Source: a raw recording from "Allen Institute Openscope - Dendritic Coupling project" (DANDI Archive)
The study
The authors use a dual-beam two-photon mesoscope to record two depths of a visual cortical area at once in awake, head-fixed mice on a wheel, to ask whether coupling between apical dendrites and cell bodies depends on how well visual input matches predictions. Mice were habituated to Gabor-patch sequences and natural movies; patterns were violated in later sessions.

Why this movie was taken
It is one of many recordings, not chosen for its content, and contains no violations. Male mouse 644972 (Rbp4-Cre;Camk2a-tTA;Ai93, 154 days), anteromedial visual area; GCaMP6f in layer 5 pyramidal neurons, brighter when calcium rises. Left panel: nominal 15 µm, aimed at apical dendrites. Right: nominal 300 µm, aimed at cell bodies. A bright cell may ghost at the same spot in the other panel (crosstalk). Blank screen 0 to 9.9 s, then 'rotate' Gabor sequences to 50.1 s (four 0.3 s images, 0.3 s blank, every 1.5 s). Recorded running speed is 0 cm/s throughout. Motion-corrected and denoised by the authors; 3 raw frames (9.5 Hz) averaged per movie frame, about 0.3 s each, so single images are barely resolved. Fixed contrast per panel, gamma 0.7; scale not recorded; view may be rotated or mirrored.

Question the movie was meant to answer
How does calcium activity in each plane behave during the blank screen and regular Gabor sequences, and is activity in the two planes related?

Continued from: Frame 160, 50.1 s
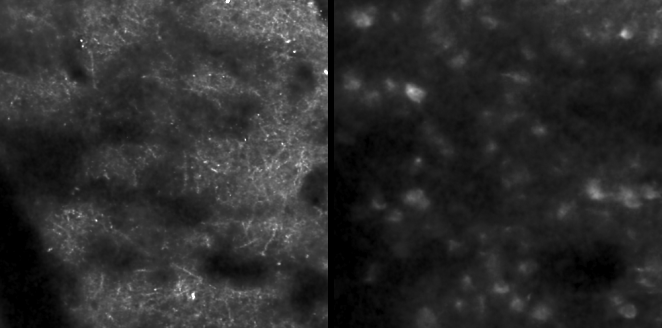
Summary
Layer 5 pyramidal neurons join a deep cell body to a tuft near the pia, and either compartment can drive the other or act alone. GCaMP6f showed sparse activity in both planes throughout. During the blank screen, several dendrite branches took up calcium together at 6.9 to 7.2 s, in step with a lower-edge soma that declined more slowly. At 16.4 to 16.7 s, during the Gabor sequences, largely the same branches and the same soma rose again, less strongly. Another soma burst to saturation six times, at 8.5 s in the blank and at 22.7, 25.5, 30.9, 36.4 and 39.0 s in the sequences. No population-wide rise followed the first Gabors at 9.9 s; the few somata rising at 9.8 to 10.1 s included two that began before the images. Small somatic groups rose at 40.7 and 42.9 to 43.2 s, two distant somata at 48.8 s, and single dendrites at 21.1, 22.1, 43.8 and 47.3 s. By 50.1 s, most somata were near their resting brightness.

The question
The movie answers this partly. Both planes show sparse, brief, mostly asynchronous calcium rises during the blank screen and the sequences, and no rise repeats reliably each cycle. Weak or unreliable visual responses cannot be excluded, because the blank lasts only 9.9 s and single images are barely resolved. The planes can be related: about 90% of the dendrite area active at 16.7 s was also active at 7.2 s, both times with the same soma, which makes one neuron the likeliest source. Smaller rises of that soma, at 25.8, 40.7 and 43.5 s, brought little or no rise in those branches. In other work, layer 5 coupling is strong but asymmetric: nearly all tuft events reach the soma, while about 40% of somatic events fade before the distal tuft (PMC6974354). Deep rises without tuft rises, as at 43.2 s, fit that. Surface-only events such as 43.8 s probably belong to cells outside the deeper plane, or to somatic firing too weak for GCaMP6f. The surface spot over the bursting soma follows its saturation and is probably crosstalk. The diffuse background of the two planes also rises and falls together (r = 0.91), but it does so in two other recordings too (0.93 and 0.77) and could be optical, so it is not evidence of coupling. Ownership remains untraced, and with no violations shown, dependence on prediction is untested.

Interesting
1. A short surface process beside the bursting soma lit strongly with two bursts (8.2, 25.2 s), weakly with two (22.7, 30.6 s) and not at all with the last two (36.4, 39.0 s), which were somewhat smaller. Because it peaks before the saturated area does and does not scale with it, crosstalk is unlikely; a dendrite engaged only by some bursts would fit. I am confident of the variation, moderately that it is a dendrite, unsure that it is this cell's. Tracing the cell and evoking bursts of known length and frequency by patch recording would test it.

2. Calcium left surface dendrites faster than the co-active soma after 7.2 and 16.7 s, as other work reports for layer 5 cells (PMC6974354), but a deep process at 43.2 to 43.8 s fell in step with its apparent soma. Clearance may depend on dendrite diameter or distance from the soma. Confidence is moderate, since saturation hides peaks and pairs are untraced. Fast imaging of sparsely labelled, traced neurons with evoked spikes would test it.

3. Surface branches behaved differently: at 6.9 s a curved branch rose while its beaded neighbour barely changed, and a distant beaded branch peaked late at 7.9 s, rose faintly at 16.7 s and lit up without the others at 43.8 s. They may belong to different cells, or one tuft may be engaged branch by branch. Other work found only about 3% of tuft transients confined to one branch (PMC6974354), which favours different cells. I am fairly sure of the difference, not the reason. Volumetric imaging of single traced tufts, with local glutamate uncaging, could decide.

